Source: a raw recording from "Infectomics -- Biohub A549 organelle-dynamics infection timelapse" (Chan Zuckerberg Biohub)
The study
The archive films live A549 human lung adenocarcinoma cells carrying fluorescent reporters on Mantis, a light-sheet and label-free microscope, uninfected or infected with a flavivirus, to follow organelles during infection. With this marker there are 16 Zika fields (well B2) and 4 uninfected fields (well A2).

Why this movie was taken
It is one Zika field (MOI 5) of that collection, not chosen for what it shows. Left panel: fluorescence, green = SEC61B (endoplasmic reticulum), magenta = pAL17 (viral infection reporter). The archive labels the well G3BP1; SEC61B is inferred from the plate name and signal pattern. From general knowledge, not the record, such sensors are anchored in the endoplasmic reticulum and move to the nucleus when cut by the viral protease. Right panel: label-free phase, same field, one plane. 67 frames, 30 min apart, 3 to 36 h after infection (archive's clock); 0.227 µm per pixel. Fluorescence is a projection that may not span the whole cell depth, shown with gamma 0.7 and fixed contrast; bright parts can saturate. Bleaching, drift and focus are uncorrected. Fields of one well may overlap.

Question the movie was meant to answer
Do the reporter's location and brightness, the endoplasmic reticulum and the cells' shape change after Zika virus is added, and if so when and in which cells?

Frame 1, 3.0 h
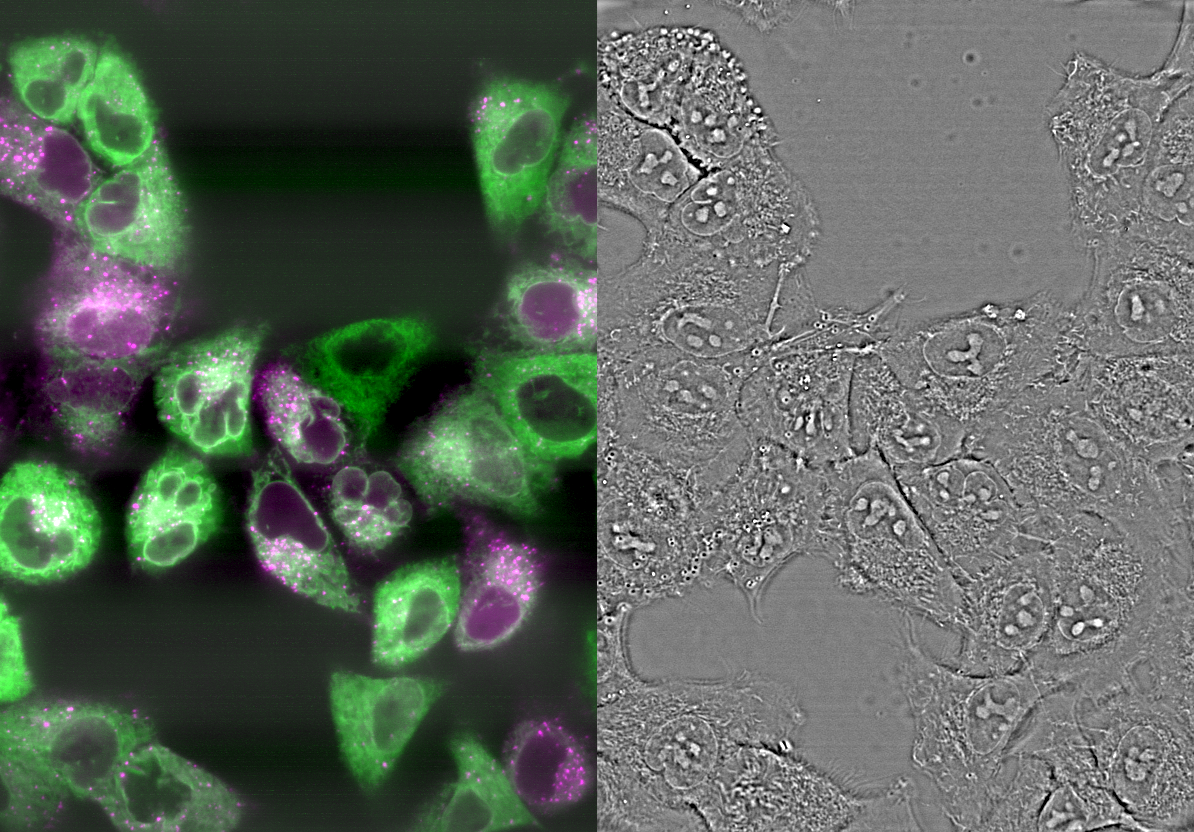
These A549 lung epithelial cells carry SEC61B, a subunit of the endoplasmic reticulum (ER) translocon, which marks the ER and the nuclear envelope continuous with it. Zika virus translates its polyprotein at this membrane, where the viral NS2B-NS3 protease and host enzymes cut it, and in other work it remodels the ER into replication compartments. The pAL17 reporter probably sits at the ER until the viral protease releases it to the nucleus, so the movie tests whether and when individual cells make that switch, and what happens to their ER and shape.

At 3 h, the cells look structurally healthy: they are flat and spread in a patchy monolayer, with distinct nucleoli in phase. SEC61B fills the cytoplasm and rims the nuclei, at levels that differ widely between cells. Several nuclei are deeply lobed or split into several compartments, probably a pre-existing trait of this line or an effect of reporter expression rather than early infection.

pAL17 also varies: many cells hold it in juxtanuclear puncta, perhaps lysosomes, Golgi-derived vesicles or aggregates, and some already show diffuse nuclear signal. Substantial protease activity is unlikely this early, so that signal is probably background, and only a later nuclear rise within the same cell would suggest cleavage.

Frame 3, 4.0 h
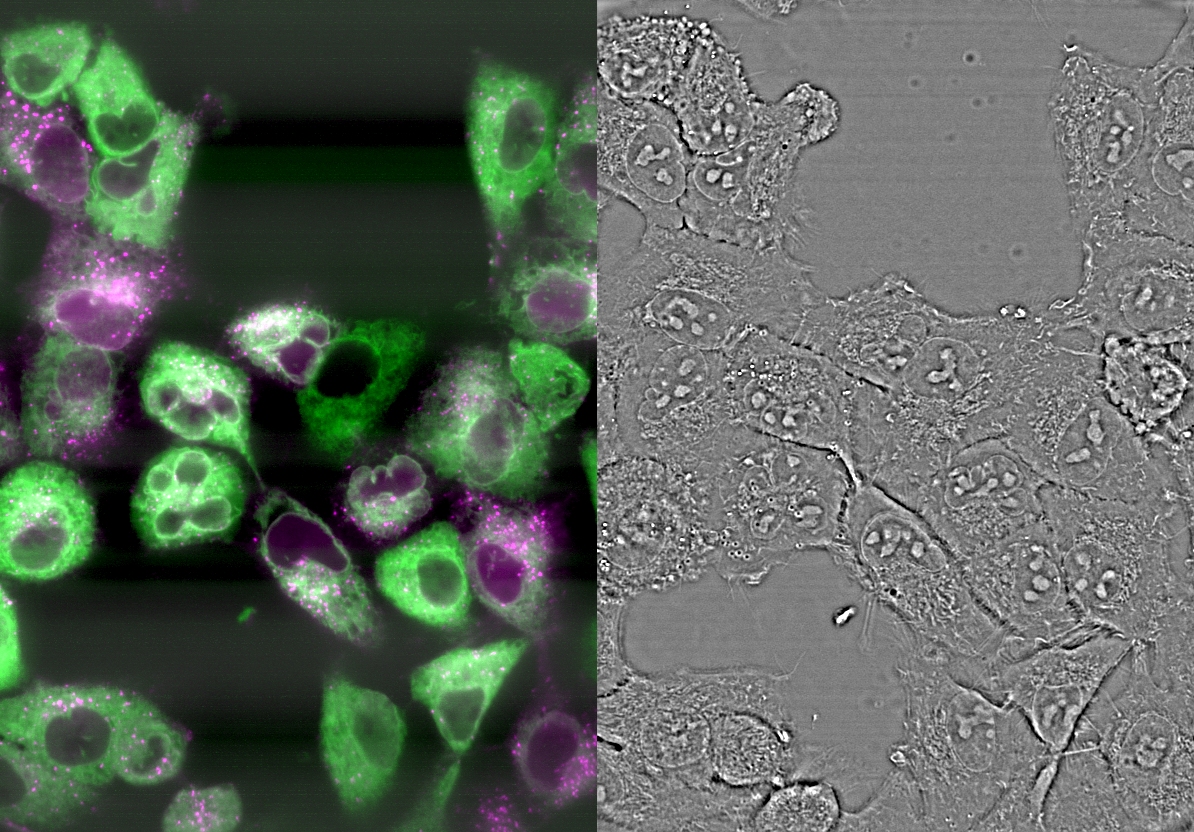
The infected monolayer is mostly moving and changing shape, with no sign yet that the viral protease is acting. pAL17 stays in juxtanuclear puncta, and no cell shows a convincing, sustained nuclear rise; cells with diffuse nuclear signal at the start still have it, which favours background. SEC61B still fills the cytoplasm and rims the nuclei in most cells.

The clearest change is in a SEC61B-bright cell among the neighbours on the right: it retracts by 3.5 h and is compact and rounded at 4.0 h, its clear nuclear outline lost. Mitotic entry is likely, because rounding and nuclear envelope breakdown fit this speed, but detachment or death is possible until it divides or respreads. A lower-left cell also contracts, but keeps a nuclear outline.

Elsewhere, cells crawl past one another, one pair stays linked by a thin SEC61B-positive strand, and the upper-left cluster extends an ER-poor protrusion into open space. Lobed nuclei rearrange their lobes without obvious injury, so they remain poor evidence of infection.

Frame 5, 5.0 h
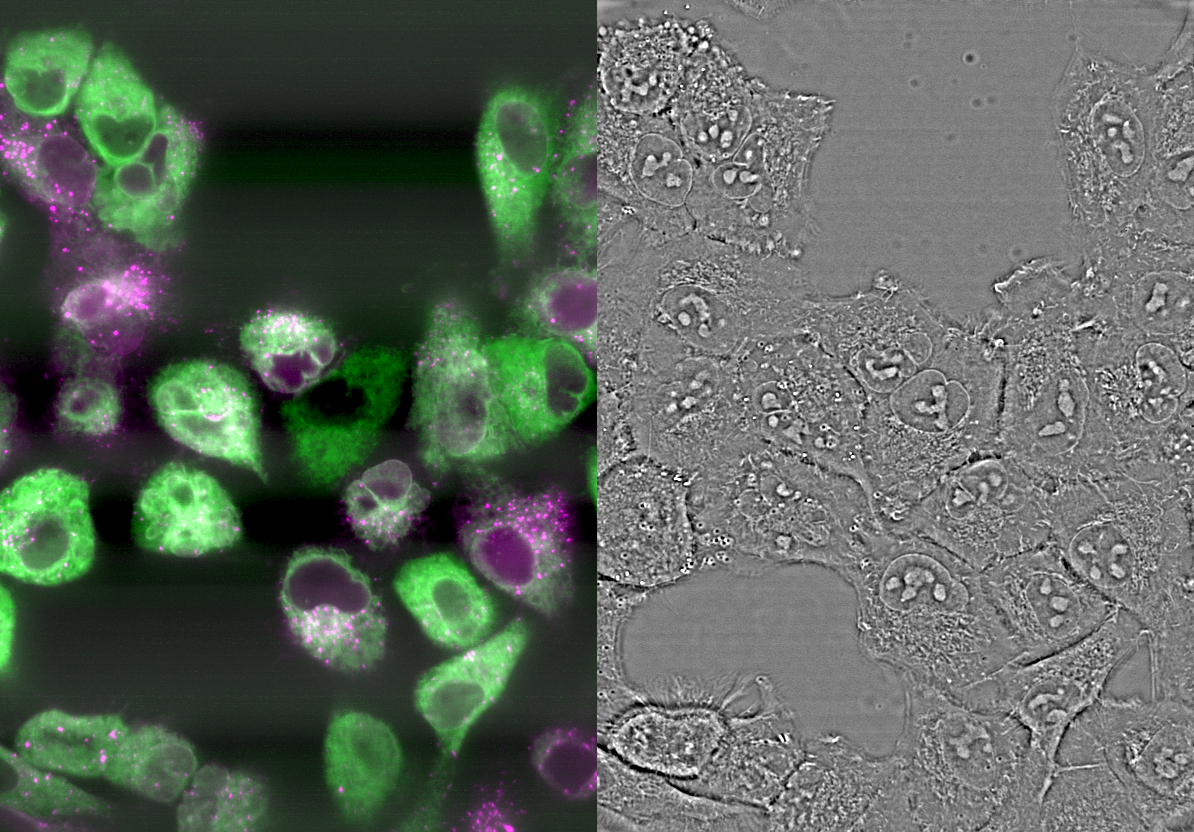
The monolayer is still remodelling through contraction and respreading, and no cell makes a convincing pAL17 switch. The compact SEC61B-bright cell on the right begins spreading again by 4.5 h and is flat at 5.0 h, with one visible nucleus, a clear envelope and nucleoli. This makes my mitosis reading unlikely: it was probably a transient, reversible contraction, although a daughter beyond the field edge cannot be excluded.

At the lower left, one cell pulls in and leaves fine retraction fibres still attached to the substrate, while its rounded neighbours flatten. The upper-left cluster's rounded protrusion gives way to a broad, flat edge, consistent with actin-driven spreading. The linked pair separates as the lower cell shortens and its thin strand disappears.

pAL17 puncta gather beside that lower cell's indented nucleus by 4.5 h, then look less concentrated, suggesting vesicle or aggregate movement rather than cleavage. SEC61B outlines shifting nuclear lobes, but shows no sustained ER reorganisation attributable to Zika.

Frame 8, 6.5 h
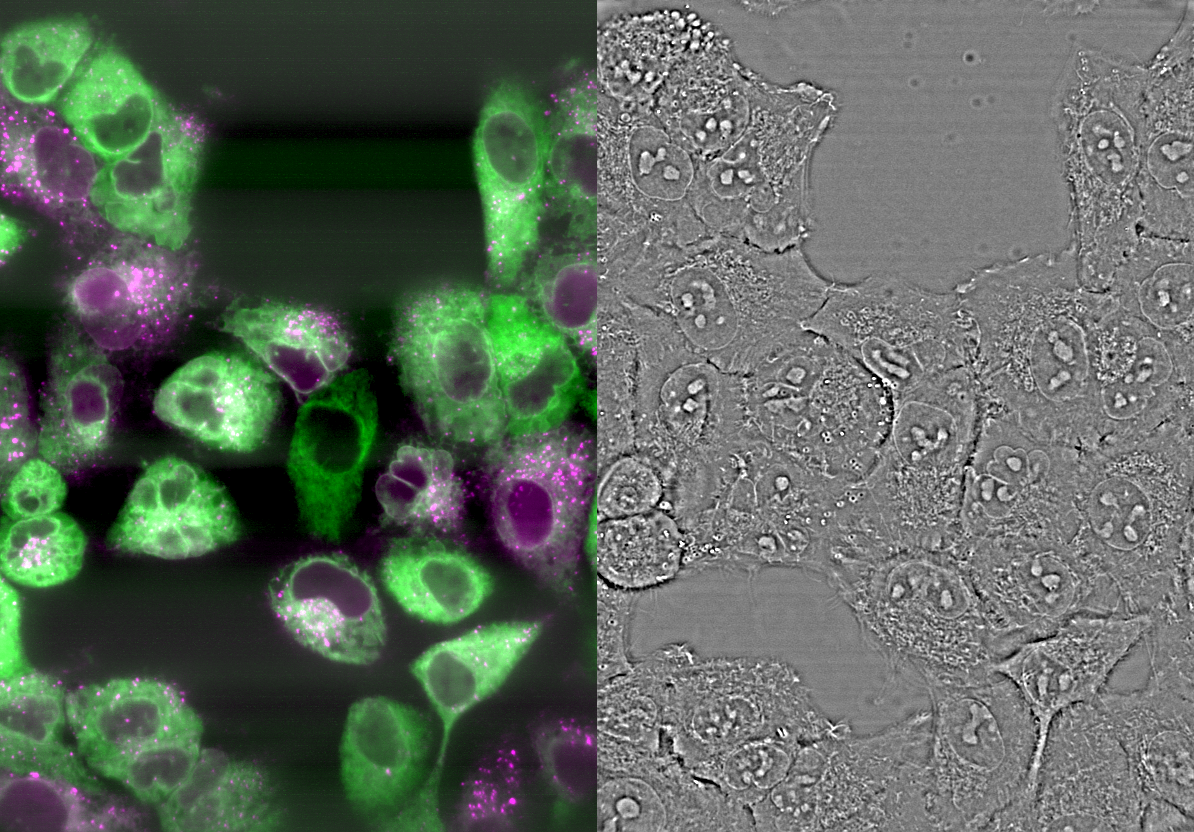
A cell at the left edge completes division, so at least this cell can still cycle after Zika addition. Its nuclear outline is visible at 5.0 h. By 5.5 h it is round, and SEC61B surrounds a central clearing with no smooth envelope, as expected once mitosis disperses the envelope into the ER. Its surface blebs at 6.0 h, probably from cortical contraction during anaphase or cytokinesis; by 6.5 h two daughters lie side by side with nuclear outlines re-forming. They look unequal, and most of the visible pAL17 puncta lie in the larger one, so puncta can be inherited unevenly without cleavage.

The contracted lower-left cell respreads by 6.0 h, so that was another reversible contraction.

Nuclear pAL17 becomes clearer in the small cell above the dividing one and in a central lobed nucleus. The former is also spreading, so flattening or focus could explain it; they are candidates to follow, not convincing switches. SEC61B shows no shared ER reorganisation.

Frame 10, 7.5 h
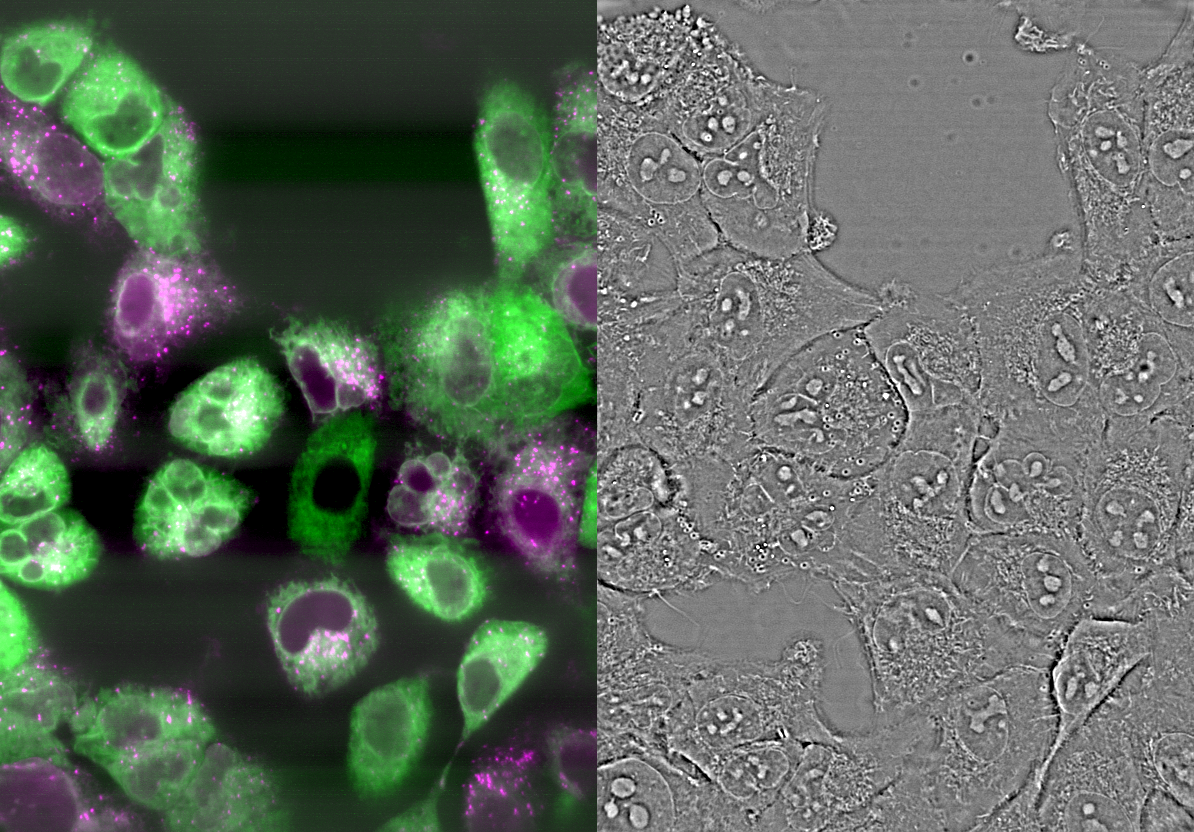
The two daughters at the left edge are leaving mitosis and respreading, and they rebuild irregular nuclei. By 7.5 h, SEC61B outlines several rounded compartments in the lower daughter, including a small separate-looking one, and the upper daughter's nucleus is also uneven. Scattered or lagging chromosomes that acquire envelope separately could produce this. Division is therefore a plausible source of the many lobed nuclei here, without involving Zika, although true micronuclei cannot be told from connected lobes in these images.

Neither pAL17 candidate has switched. The small cell above the daughters loses its nuclear contrast by 7.0 h and does not regain it clearly, so the earlier rise was probably a change in shape or focal depth. The central lobed nucleus keeps its signal, but unevenly between lobes, probably because ER overlies some of them.

The spindle-shaped cell at the lower right contracts its body while its trailing process thins, consistent with retraction during migration. SEC61B shows no shared ER reorganisation.

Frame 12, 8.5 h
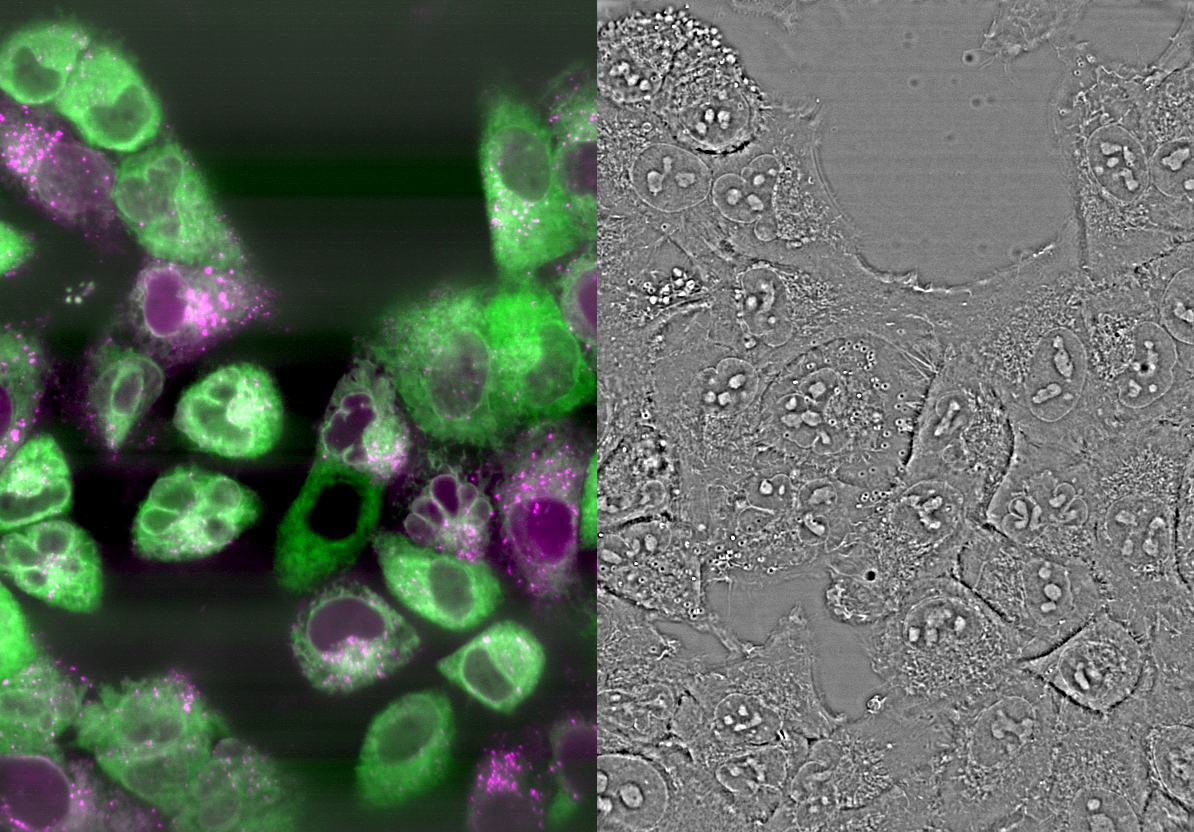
The monolayer keeps migrating and reshaping, without a convincing pAL17 switch or a shared ER change. The lower-right spindle cell loses its long process by 8.0 h and is broader and compact by 8.5 h, supporting the earlier reading of tail retraction. Around the upper gap, neighbouring cells now share a smooth, concave edge, probably an actin-rich lamella under tension.

Nuclear lobes rearrange while their envelopes persist: in the cell right of centre, they fan out like petals, and in the cell below centre a deep indentation becomes shallower. SEC61B and pAL17 puncta fill that hollow, where the centrosome and Golgi often lie, so cytoskeletal forces there may help shape the nucleus.

The upper pAL17-rich cell gathers larger-looking puncta beside its nucleus without a clear nuclear rise, favouring vesicle clustering or fusion over cleavage. A SEC61B-positive cell near the centre, with a dark nucleus, shows almost no pAL17, so that cell could be infected without the reporter revealing it.

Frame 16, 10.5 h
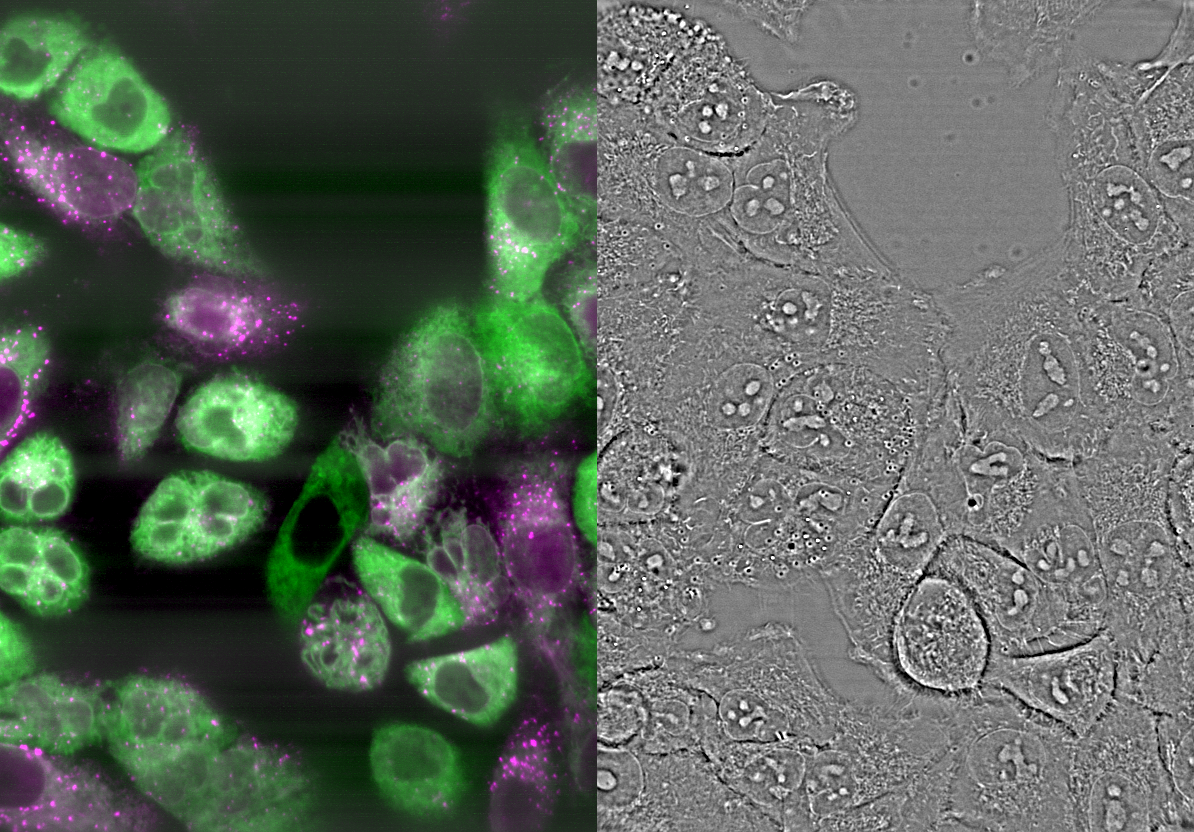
A second cell, below centre, appears to enter mitosis, so division continues about 10 h after Zika addition. Its indented nucleus becomes smoothly oval as the cell narrows by 10.0 h. By 10.5 h the cell is round, its nucleoli and continuous envelope are gone, and its diffuse nuclear pAL17 and puncta are redistributed through the cell, as expected when the nuclear barrier opens. SEC61B forms curved sheets around many small dark spaces rather than one clear central zone. Those spaces could be chromosomes still wrapped in ER, which in other cells can lead to missegregation and micronuclei, but vacuoles are possible; its daughters' nuclei should help tell.

The lower-right triangular cell rounds at 9.0 h but keeps its nucleus and respreads by 9.5 h, another reversible contraction. In the upper pAL17-rich cell, puncta disperse again, so their earlier gathering was probably reversible clustering rather than fusion. No cell shows a sustained nuclear pAL17 rise, and interphase cells share no ER change.

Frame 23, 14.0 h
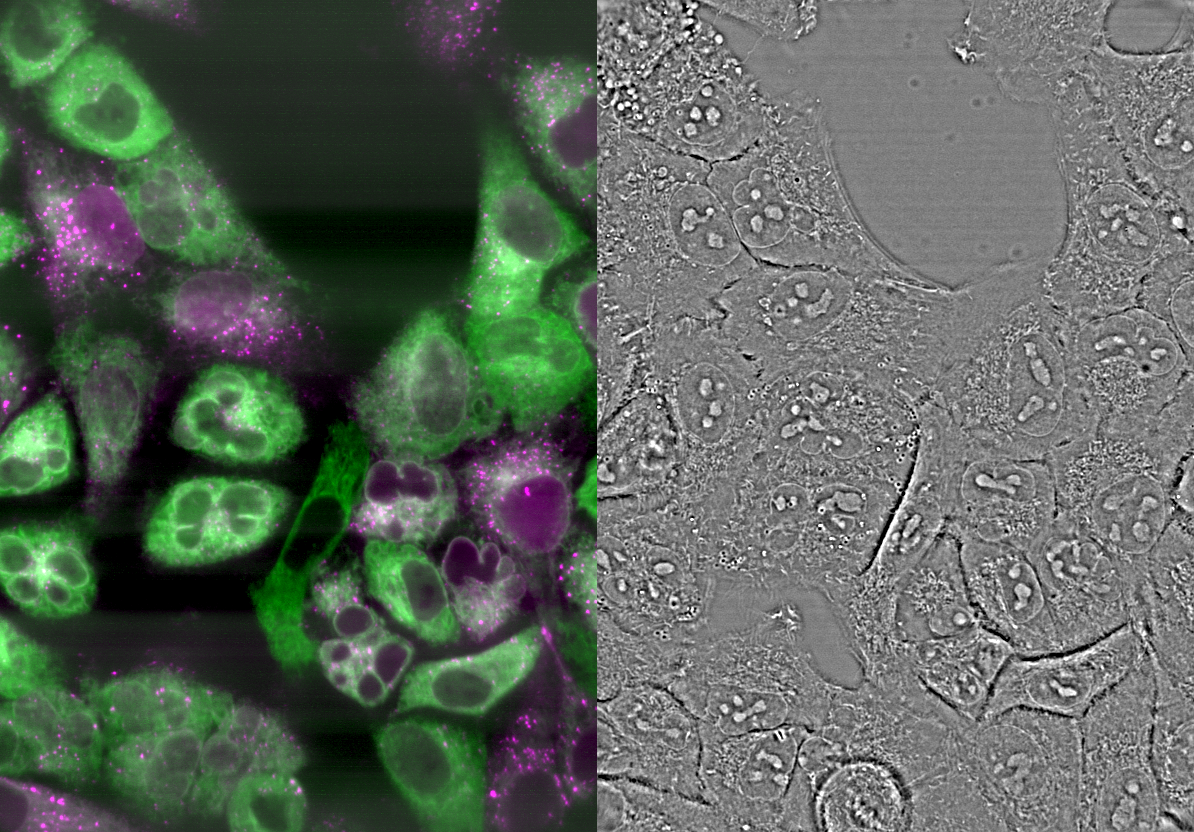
The cell below centre divides, and its daughters support mitosis as a source of multilobed nuclei. It stays round through 11.5 h as the small spaces between SEC61B sheets give way to a more central clearing, then blebs strongly at 12.0 h. Two spreading daughters are visible by 13.0 h. By 14.0 h, SEC61B encloses several rounded nuclear compartments in the lower one. This favours ER-wrapped chromosomes over vacuoles, though missegregation is not directly visible; in other cells, chromosomes ensheathed by ER delay mitosis and often end in micronuclei (PMC9066052). Another rounded cell at the bottom is probably entering mitosis.

pAL17 still gives no convincing switch. In the large pAL17-rich cell right of centre, the nucleus dims at 11 to 13 h and by 14.0 h has only regained its level of 7 to 9 h. The two lobed nuclei beside it stand out where little ER overlies them, but their own pAL17 does not rise, and the upper-left nucleus also holds its earlier level. Any protease activity by now is below what this reporter reveals.

The pAL17-poor, dark-nucleus cell elongates, squeezing its nucleus. SEC61B shows no shared interphase reorganisation.

